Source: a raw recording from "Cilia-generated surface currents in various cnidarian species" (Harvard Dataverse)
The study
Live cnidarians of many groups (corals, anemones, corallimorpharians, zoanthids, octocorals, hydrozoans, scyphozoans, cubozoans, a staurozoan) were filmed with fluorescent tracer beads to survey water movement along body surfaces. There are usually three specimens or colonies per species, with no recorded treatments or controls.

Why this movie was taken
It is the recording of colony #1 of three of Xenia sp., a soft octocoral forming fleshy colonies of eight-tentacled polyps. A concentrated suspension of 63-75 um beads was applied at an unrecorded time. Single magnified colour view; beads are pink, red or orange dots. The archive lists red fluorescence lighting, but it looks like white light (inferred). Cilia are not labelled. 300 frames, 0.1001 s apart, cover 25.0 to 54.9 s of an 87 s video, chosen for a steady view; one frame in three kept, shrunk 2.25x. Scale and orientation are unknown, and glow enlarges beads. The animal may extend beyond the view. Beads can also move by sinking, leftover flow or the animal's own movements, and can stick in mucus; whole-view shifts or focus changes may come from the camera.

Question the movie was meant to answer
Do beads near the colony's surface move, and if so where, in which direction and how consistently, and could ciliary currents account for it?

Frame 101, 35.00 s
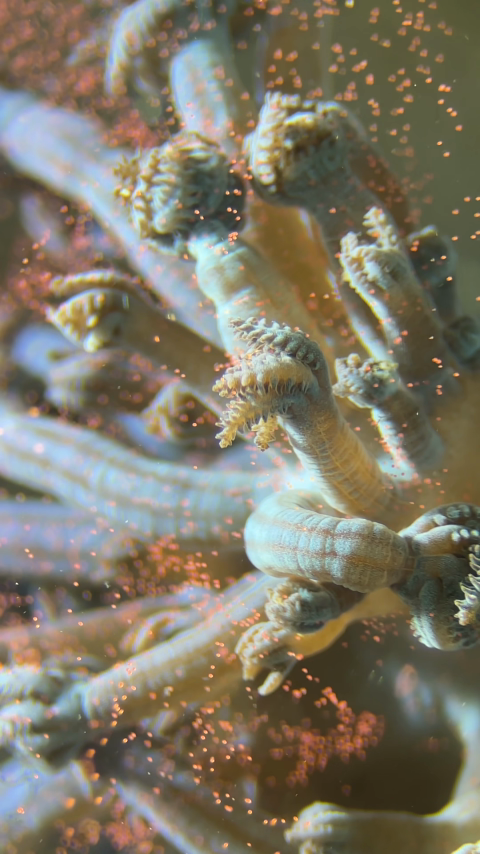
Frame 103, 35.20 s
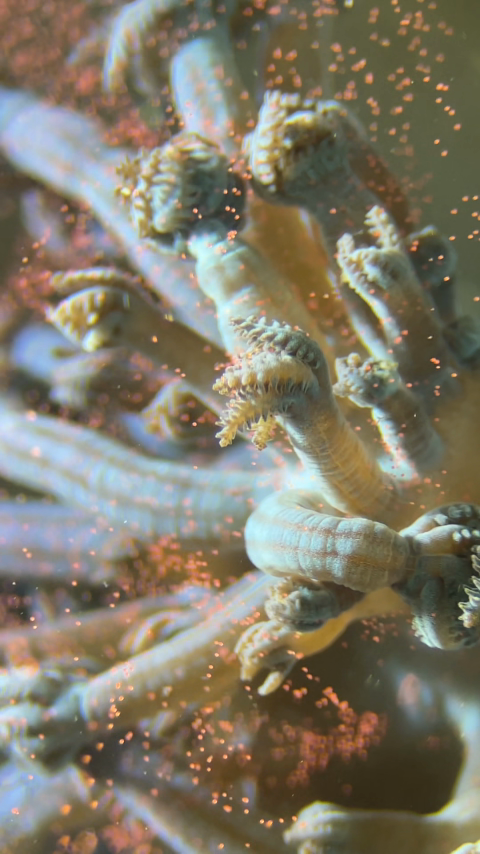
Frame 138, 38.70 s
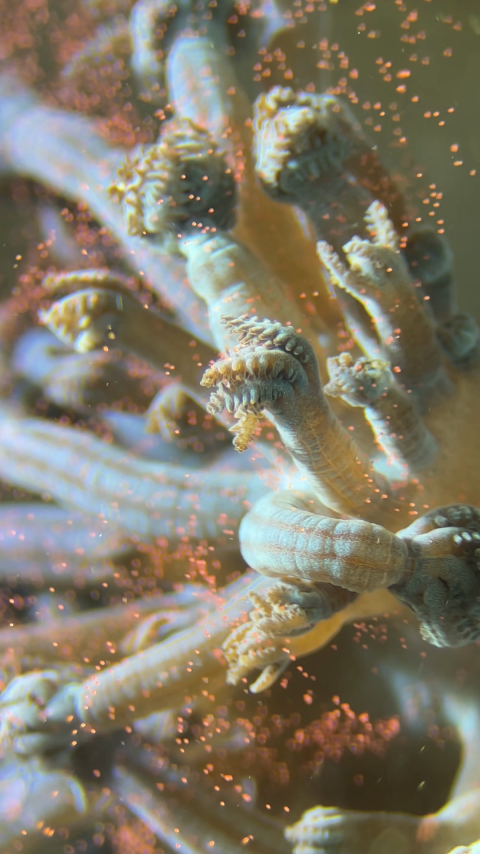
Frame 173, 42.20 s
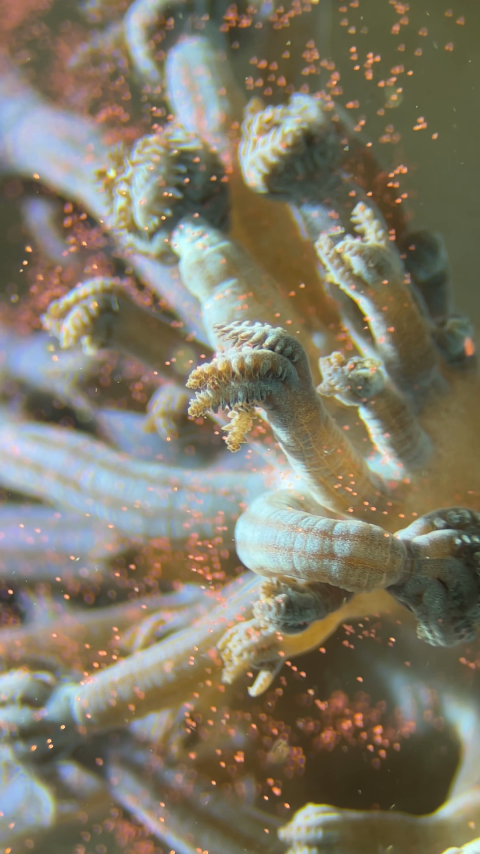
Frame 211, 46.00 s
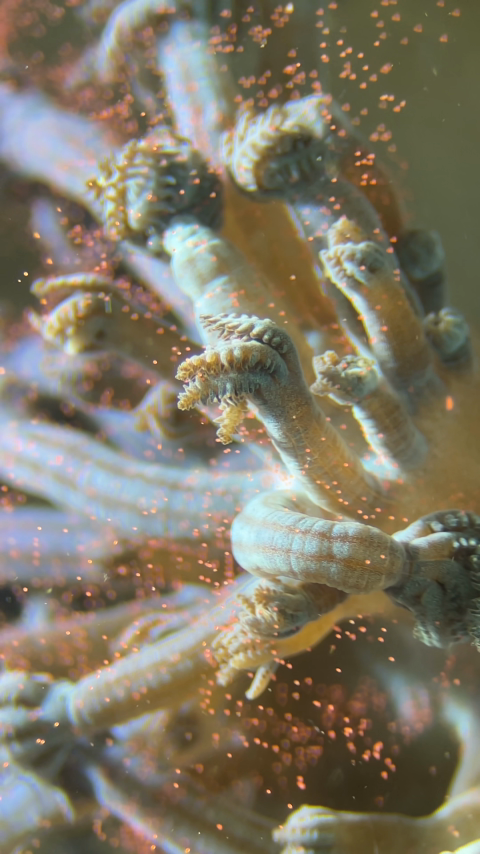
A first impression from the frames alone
Bead flow reverses from a decaying outflow to a strengthening inflow. The notes record early beads streaming outward and slowing, nearly stopping over the pale columns by about 36 s, then moving toward the colony base from several sides at about 0.1-0.3 mm/s. Leftover delivery flow should decay rather than reverse and grow. The inference is that the colony draws water in through ciliary currents, summed pulsing or both; slow dish recirculation remains possible. The inflow also fills gaps between columns and does not surge with any single stroke.

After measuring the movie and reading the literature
Water turns back toward one soft coral colony
After a puff of beads pushed water away from a Xenia soft coral, the outward flow over its columns died within about 10 seconds and beads then drifted inward ever faster; this full turnaround was seen after one of three filmed deliveries, and what drives it was not tested.

No control exists for what drives this flow: no inert model, relaxed muscles, arrested cilia or lamp test. The one causal test possible here, whether the inflow follows the visible pulses, came out null for the distant stream (at most 0.7 px/s on about 9, p=0.30). The full turnaround was seen after 1 of 3 deliveries.

In this movie it is clear. After the puff at about 25 s, beads over the pale columns streamed outward, slowed to nothing by about 32-36 s, then came back, levelling near 10 px/s (roughly 0.14 mm/s) from 49 s. Water at the top and lower left turned at 38-40 s. The right side was inward throughout and did not reverse, and the bottom strip is weak.

Could the analysis have made it? Substrate drift is about 4 px in 28 s. Late convergence remains in sharp beads, in blurred beads and without the right strip; 53 of 64 beads slow as they approach, and 5 of 6 long tracks turn. Flow in depth is invisible, so the image shows convergence in projection only. The excerpt ends at 54.9 s of 87 s, so later flow is unknown.

The other files give limited support. 'Colony #2' shows, by its landmarks, the same colony with another puff. Divergence fell on a similar course and just crossed zero, but the left and bottom still ran outward when it ended about 15 s after the puff, before this movie's inflow was strong. Before that puff it was convergent, chiefly from right and bottom. Colony #3 stayed divergent, with a moved camera.

Surface cilia are unlikely: inflow is equally fast over columns and gaps, and the source paper finds no surface currents in Xenia and no surface cilia in six other octocoral genera. Pulsing is favoured weakly: one crown pulses every 4.3 s, and single Xenia polyps are known to draw water from below and the sides (PMC12377810). Against it, strokes do not grow with the inflow, and faster pulsing in the colony #2 file brought no left-column inflow. Recirculation, a settling dense suspension and lamp convection remain open.

What is left as new is modest: a timed return of water toward one colony after one puff, in an animal the source paper treats as dependent on ambient flow. An inert model given the same puff would decide first.

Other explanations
1. Flow set up by delivery: dish recirculation or a dense suspension settling into the colony (about 30%). For: 20 x 10 cm container, 1-2 cm of water over the specimen, salinity adjusted for the beads; the left stream did not return after the second puff and colony #3 did not converge; right-side inflow in main was there from the start. Against: strengthens for about 20 s on left, top and lower left. Convergence before the second puff is no clear argument, since an earlier delivery may have preceded that excerpt.
2. Thermal convection from the lamp (about 15%). Would be steady and rebuild after mixing; no direct evidence, untested.
3. Ciliary current on the columns (about 5%). Against: equal speed over columns and gaps (9-13 px/s); source paper lists Xenia without surface currents and found no surface cilia in six other octocoral genera. Xenia was not stained.
4. Sinking or perspective (below 3%). Sinking under 1 cm/min is of similar speed, but uniform sinking cannot converge; with an assumed 60 mm working distance perspective gives about -0.006/s against -0.045. Late beads do not lose contrast (1.19).
5. Polyp re-extension (about 2%). Crowns move outward about 2.5 px/s, steadily.
6. Camera drift (below 1%). The remainder is unassigned.

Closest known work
PMC12377810 (opened; passages): PIV around single Xenia umbellata polyps; incoming water balances the pulsation jet and comes from below and the sides. Same: inflow near a pulsing xeniid. Differs: single polyps, colony implications presumed, no recovery after a disturbance in the passages read. Left as new: a timed turn from outflow to inflow after one puff at one colony, cause unproven. Kremien et al. 2013 and Samson et al. 2019: not opened, seen only as cited there. PMC13111671 (opened): source; no surface currents in Xenia. PMC7200650 and PMC13319206 (abstracts only): ciliary flows in Porites and black corals. No paper found on flow or pulsation recovering after a puff.

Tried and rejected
First detector also picked up tentacle texture; replaced by red minus green, same result. Per-frame velocity medians were locked to 2.5 px/s steps, so that pulse test was replaced by smoothed within-track residuals. Blurred beads were too sparse here to show a return flow. A grid fit failed on an empty window and was redone with looser cells. Colony #2 was rejected as an independent replicate. On review I dropped two claims: that all sides reverse, and that convergence clearly repeats after the second puff.

